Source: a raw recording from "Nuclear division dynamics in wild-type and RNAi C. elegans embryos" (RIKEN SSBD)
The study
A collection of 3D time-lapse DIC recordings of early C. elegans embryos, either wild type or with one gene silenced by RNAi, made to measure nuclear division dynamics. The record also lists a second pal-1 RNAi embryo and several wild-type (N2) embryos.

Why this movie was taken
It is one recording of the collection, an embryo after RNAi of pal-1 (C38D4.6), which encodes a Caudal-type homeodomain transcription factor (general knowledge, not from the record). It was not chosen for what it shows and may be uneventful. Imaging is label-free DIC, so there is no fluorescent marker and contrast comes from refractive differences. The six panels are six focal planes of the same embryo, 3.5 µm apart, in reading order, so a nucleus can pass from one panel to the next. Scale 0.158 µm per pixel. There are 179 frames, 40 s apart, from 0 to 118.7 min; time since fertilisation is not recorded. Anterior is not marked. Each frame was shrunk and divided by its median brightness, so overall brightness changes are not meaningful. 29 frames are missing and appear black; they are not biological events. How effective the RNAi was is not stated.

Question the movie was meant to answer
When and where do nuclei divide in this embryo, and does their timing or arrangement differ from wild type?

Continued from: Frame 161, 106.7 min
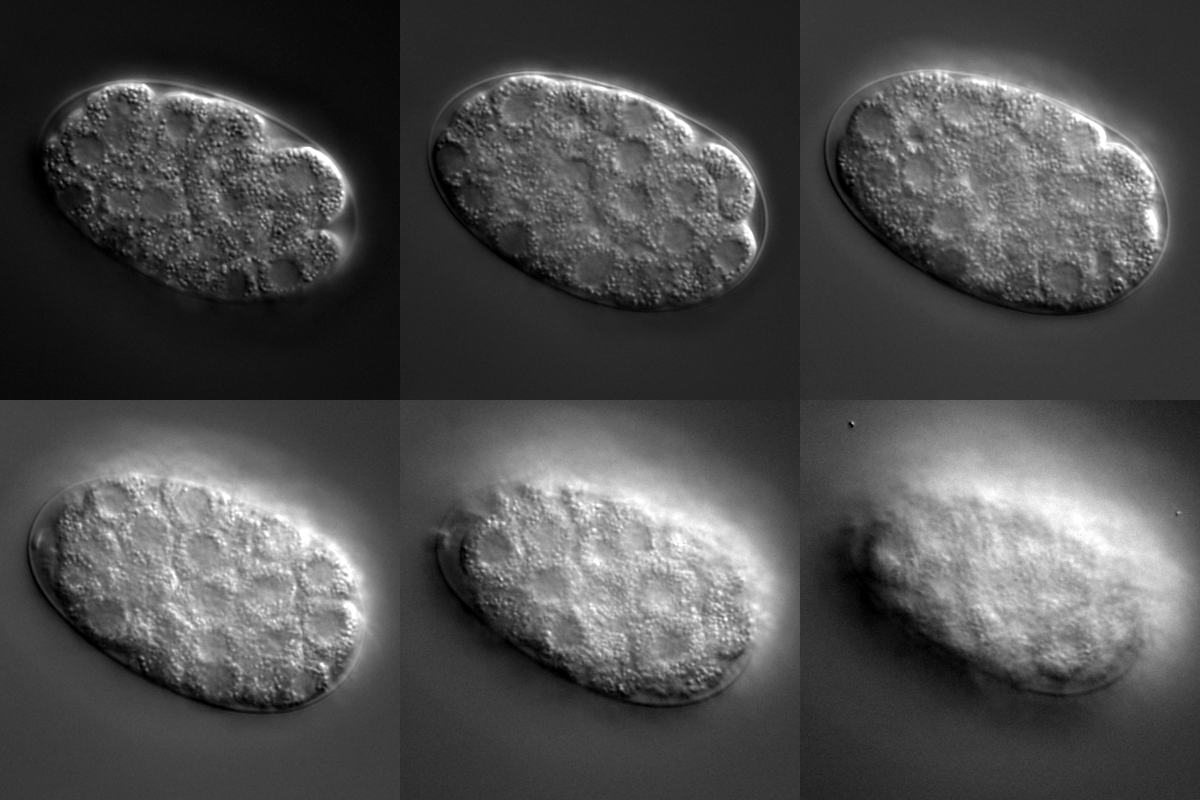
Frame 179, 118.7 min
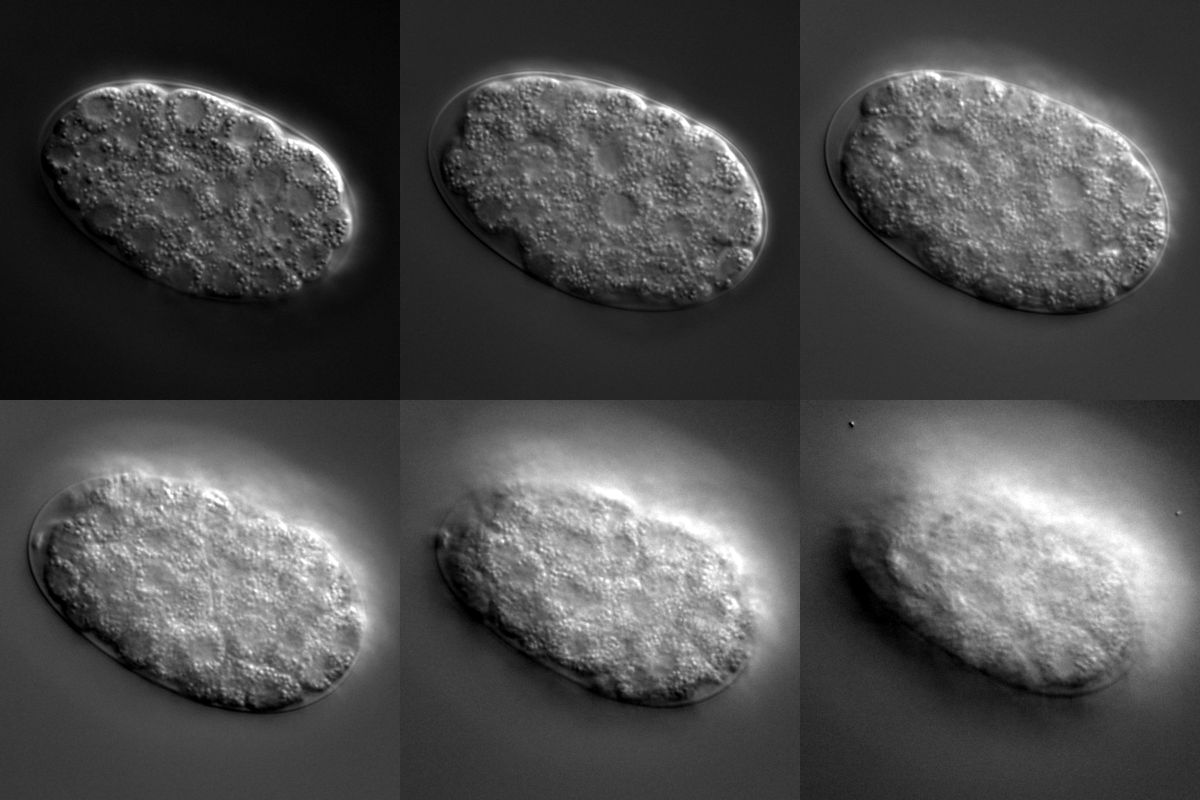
Most AB cells go through another clustered division, probably taking the lineage from about 32 towards 64 cells, although the daughters cannot all be traced. Their large nuclei remain distinct through about 108.7 min, but many are blurred or gone by 110.7-112.7 min. The surface then becomes scalloped as cells round and furrow, and by 118.7 min smaller nuclei lie along the ventral edge. About 26 min separates this breakdown from the last, so the cycle is similar or slightly longer; four wild-type embryos of the collection show 25-27 min.

Two large nuclei persist deep in the mid-body at 118.7 min, fitting the slow, internalised E descendants, though MS cells are not excluded. A dorsal-anterior indentation appears from about 116 min, among rounding cells, and is most simply a cleavage furrow.

The posterior bulge largely flattens by 110.7-112.7 min, again arguing against detachment, while brief clefts in deeper planes suggest posterior divisions. No clear pal-1 effect emerges by the end, but PAL-1-dependent fates and later morphogenesis remain untested.

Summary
The early embryo divides without growing, partitioning zygotic cytoplasm inside a fixed eggshell. In wild type, PAR polarity makes unequal daughters and helps set lineage-specific cycle lengths, while PAL-1 specifies C and D fates later. P0 divided unequally near 4-5 min into AB and P1. AB divided near 17-18 min and P1 near 20 min, giving four cells whose contacts permit Notch and Wnt signalling (26.7 min). The AB pair divided near 31 min, skewing under confinement; EMS followed by 35.3 min and P2 near 38 min, giving eight interphase cells at 42.0 min. AB rounds followed, with envelope breakdown clustering near 44, 62, 86 and 112 min. MS divided near 52 min, E near 54 min, C near 57 min and P3 probably near 65 min. From 77-78 min, at about 26 cells, the E daughters Ea and Ep sank from the posterior ventral surface, which is probably the start of gastrulation; Ea moved in by about 8 µm before dividing near 90 min. By 118.7 min many small nuclei lay near the surface, with larger ones deeper.

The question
The movie answers this in large part. Nuclear divisions are well ordered: AB leads P1, both AB cells divide together, then EMS, then P2, and later AB, MS, E, C and P3. Spindle axes and cell positions resemble known wild type. Compared with wild-type embryos of the same collection, the later AB rounds show no clear shift: the last two intervals are about 24 and 26 min here, against 23-25 min in three embryos and 25-27 min in four. Ea and Ep divide about 36-40 min after birth, probably, near the published 40-42 min (PMC4152275). Individual AB nuclei cannot be traced securely beyond about 15 cells, missing frames hide several anaphases, C and D divisions were not timed in controls, and knockdown strength is unknown. Normal timing therefore does not exclude changed C or D fates.

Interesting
1. A posterior-ventral groove forms from 77-78 min as Ea sinks beneath it, a nucleated posterior cell, probably P4 or of the D lineage, hooks over the rim, and the surface closes by 96 min. Wild-type endoderm ingresses at this stage (PMC3583717), and a second pal-1 RNAi embryo also forms the groove, so this is probably normal gastrulation. The posterior cell bulges again by 102 min; its identity and cause are uncertain. Membrane and myosin markers in control and pal-1 RNAi embryos would test whether PAL-1 matters here.

2. The cells appear to roll together around the long axis between 38.7 and 42.0 min, the ventral side turning toward the first plane, while the anterior body stays in its plane. Chiral cortical flow or passive repacking could drive it. I am moderately sure of the roll, less of its cause. Finer z-stacks and temperature-sensitive nmy-2 inactivation would help.

3. AB breakdowns are spaced about 15, 18, 24 and 26 min apart, so the largest slowing comes in one step, and wild-type embryos show similar last intervals. This could reflect limiting replication or mitotic factors. The last interval is less certain because nuclei desynchronise. Histone-GFP lineaging with matched controls would check it.

